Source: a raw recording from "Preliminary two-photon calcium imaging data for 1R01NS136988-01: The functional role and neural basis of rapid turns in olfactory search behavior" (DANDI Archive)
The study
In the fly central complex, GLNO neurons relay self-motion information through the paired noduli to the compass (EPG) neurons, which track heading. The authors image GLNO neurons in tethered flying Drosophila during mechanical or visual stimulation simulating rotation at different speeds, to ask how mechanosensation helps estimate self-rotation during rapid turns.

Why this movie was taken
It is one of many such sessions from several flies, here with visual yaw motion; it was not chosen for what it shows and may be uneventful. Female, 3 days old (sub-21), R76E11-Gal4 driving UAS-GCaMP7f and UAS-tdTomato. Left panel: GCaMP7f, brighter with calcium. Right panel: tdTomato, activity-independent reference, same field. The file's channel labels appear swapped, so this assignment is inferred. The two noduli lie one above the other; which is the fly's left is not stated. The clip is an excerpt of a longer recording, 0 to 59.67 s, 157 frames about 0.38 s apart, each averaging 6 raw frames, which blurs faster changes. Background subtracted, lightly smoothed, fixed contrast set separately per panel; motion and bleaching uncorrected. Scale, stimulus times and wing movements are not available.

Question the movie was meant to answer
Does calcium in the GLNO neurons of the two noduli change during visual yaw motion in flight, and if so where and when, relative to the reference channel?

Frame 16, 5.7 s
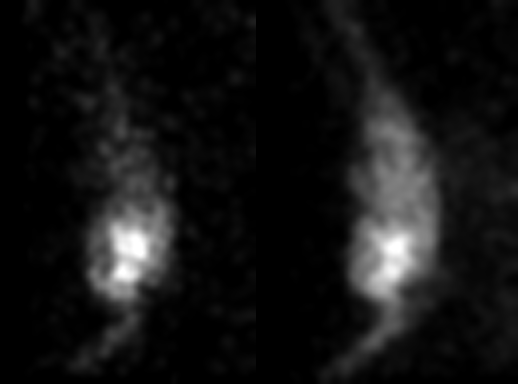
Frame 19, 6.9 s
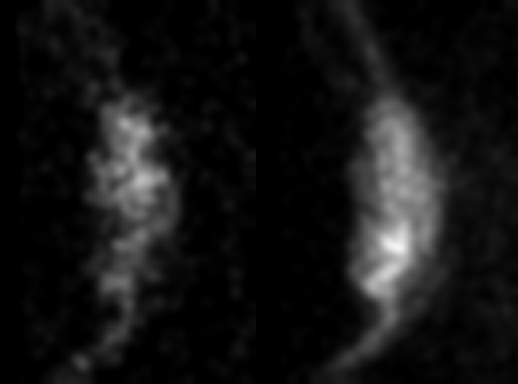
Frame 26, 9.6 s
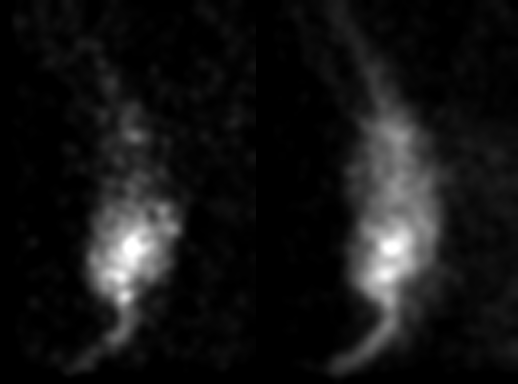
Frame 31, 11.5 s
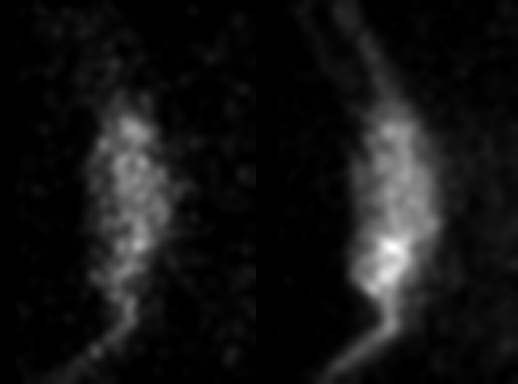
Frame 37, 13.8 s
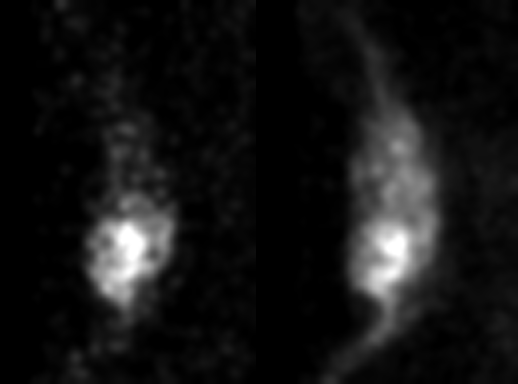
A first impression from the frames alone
Axonal calcium trails its terminals, more so farther from the nodulus. Frames: the lower bundle stays visible with GCaMP7f when its terminals are nearly empty (25.6, 37.5, 43.6 s) and is weak early in some surges (13.8, 23.3 s) before strengthening later (15.3 s). Earlier notes put the lag near zero at the neck and at about 0.4-0.8 s farther out. Inference: if spikes travel toward the terminals, conduction is far too fast to cause this, and the order is opposite to simple propagation. Slower axonal calcium entry or clearance, a different sensor load, or calcium spreading back from the terminals are possible. The bundle may also contain axons of other cells. tdTomato changes there at some moments (13.8 s), so focus contributes to single events.

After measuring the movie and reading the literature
Calcium lags farther along one fly's nerve bundle
In both recordings of one flying fly, calcium in the nerve bundle feeding one nodulus changed about 0.2 s after its endings when measured close to them and about 0.6 s after when measured farther out, but most bundles in four other flies showed no such growth, and mixed fast and slow signals could explain it.

What cannot be tested comes first: no full-rate frames, scale, stimulus times or voltage are available, so mechanism and speed along the axon stay open.

GLNO cells take input in the gall and lateral accessory lobe and end as boutons in the same-side nodulus [21], so the bundle leaving the lower nodulus should hold axons of the terminals beside it. Its calcium does follow the lower nodulus and oppose the upper one [15].

The reader's observation holds in this movie. From neck to image edge the tdTomato-normalised bundle trails its terminals by 0.2, 0.2, 0.3 and 0.6 s [15]; far minus near is 0.4 s (0.3-0.8) [16]. The result survives omitting registration [16], tdTomato and shift as regressors [14], frames of stable tdTomato [29] and correction of bleed-through in the reference [33]. Rises and falls are both late [20]. A second recording of this fly agrees (0.1, 0.2, 0.3, 0.6 s) [16], though a common delay is less clearly excluded there (7.5% of null runs, against 0.2%) [29]. Several frames the reader quoted are weaker, reflecting focus or baseline [20].

It is narrow. It appears in one of this fly's three bundles; the upper tracts give 0.2 s with intervals including zero [16]. In four other flies, 7 of 9 measurable bundles show no gradient, although an injected one would have been found in 76-97% of runs across the nine; the other two, both in one fly, reach 0.3 s without excluding zero [16, 33]. What is general is a short lag: 29 of 36 segments lie at 0.1-0.3 s [16].

The likeliest account is ordinary. Shafts carry a slower copy of terminal calcium, a compartment difference of a known kind [28, 30], and a zero-lag terminal signal fades along the bundle. One shared slow component plus that signal fits as well as separate kinetics at each position [33]. Evidence is mixed: off-axis light follows the terminals more promptly in the main movie but not in the repeat [29], and it is unclear why mixing would not show elsewhere. Motion contributes, since far tdTomato falls as the nodulus brightens [15, 33], but a stretch with little tdTomato change already lags 0.5 s [16]. Spread from terminals predicts damping, which is not seen [20]. Conduction toward the terminals has the wrong sign.

Frame averaging treats all regions alike and cannot create the order; smoothing and depth projection could create the mixing near the neck. The searches found no report in GLNO neurons [17, 23, 25]; the nearest paper opened concerns larval nociceptors [30]. Longer tract segments at full rate in more flies would decide.

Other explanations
1. Motion or focus alone: 15%. For: far tdTomato r -0.45 (bleed-corrected -0.52) with the lower nodulus; vertical shift r -0.64, still -0.41 (main) and -0.37 (repeat) after bleed correction. Against: lag survives normalisation, regression and stable frames; the 60-75 px stretch has tdTomato r only -0.12 yet lags 0.5 s.
2. Truly position-graded axonal lag (spread from terminals, or graded kinetics): 10%. For: both recordings, rises and falls late. Against: diffusion should damp the signal, but modulation does not fall (0.42, 0.34, 0.34, 0.41; 0.48, 0.41, 0.38, 0.55); absent in 7 of 9 measurable bundles of other flies and not resolved in this fly's upper tracts.
3. Other labelled axons with their own time course in the far bundle of this fly: 10%. For: a bundle peculiarity would explain why one bundle in one fly shows it. Against: far quarter still follows its own nodulus (0.38) and opposes the other (-0.44). Axon identity untested.
4. Chance: 5%. Common-tau null 0.2% (main), 7.5% (repeat); but the bundle was selected from many.
5. Conduction toward terminals: excluded by sign (bundle trails) and speed (established knowledge).

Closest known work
PMC8390926 (opened by passages) is nearest: in fly larval class IV neurons dendritic calcium rises later than axonal by 500 ms or more, axonal signals more transient. Same: parts of one fly neuron differ in calcium timing by about half a second. Differs: larval sensory dendrite against axon, laser damage, not shaft against terminals, and dendrites rose almost together, not graded. Left as new: only the shaft-behind-terminal lag in GLNO neurons in flight, and one fly's gradient.
PMC6664352 (opened by passages): review; the signal is a convolution of calcium and indicator, and decay depends on compartment volume. Mammalian; no distance-graded axon lag in the passages read.
PMC6283239 (opened by passages): anatomy of the R76E11 neuron, input in gall and lateral accessory lobe, output in NO1, same side. No physiology.
PMC6582627 (opened by passages): bouton calcium kinetics differ between cell types; no axon lag in the passages read.
PMC4889576 (abstract in search only): calcium channels on axon shafts of mouse nerve.

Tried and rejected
Frame-by-frame visual reading as evidence: rejected, tdTomato varies by about 40% in the quoted frames. Lower bundle belonging to the upper nodulus: rejected. Registration: rejected, unregistered lags agree. Frame-edge clipping alone: rejected, 60-75 px already lags 0.5 s. Bleed-through in the reference: rejected as cause, corrected lags identical. Slow clearance only: rejected, rises are late too. Low power in other flies: rejected for most bundles. Averaging 6 raw frames acts alike on all ROIs of a frame and cannot by itself make one lag another, but limits resolution; the 1.2 px smoothing and projection through depth can mix terminal and axon light near the neck; the 60 s excerpt limits event number. Lags of single segments move by 0.1-0.3 s with the time window used (sub-03 far-near 0.2 s in a check, 0.0 s).

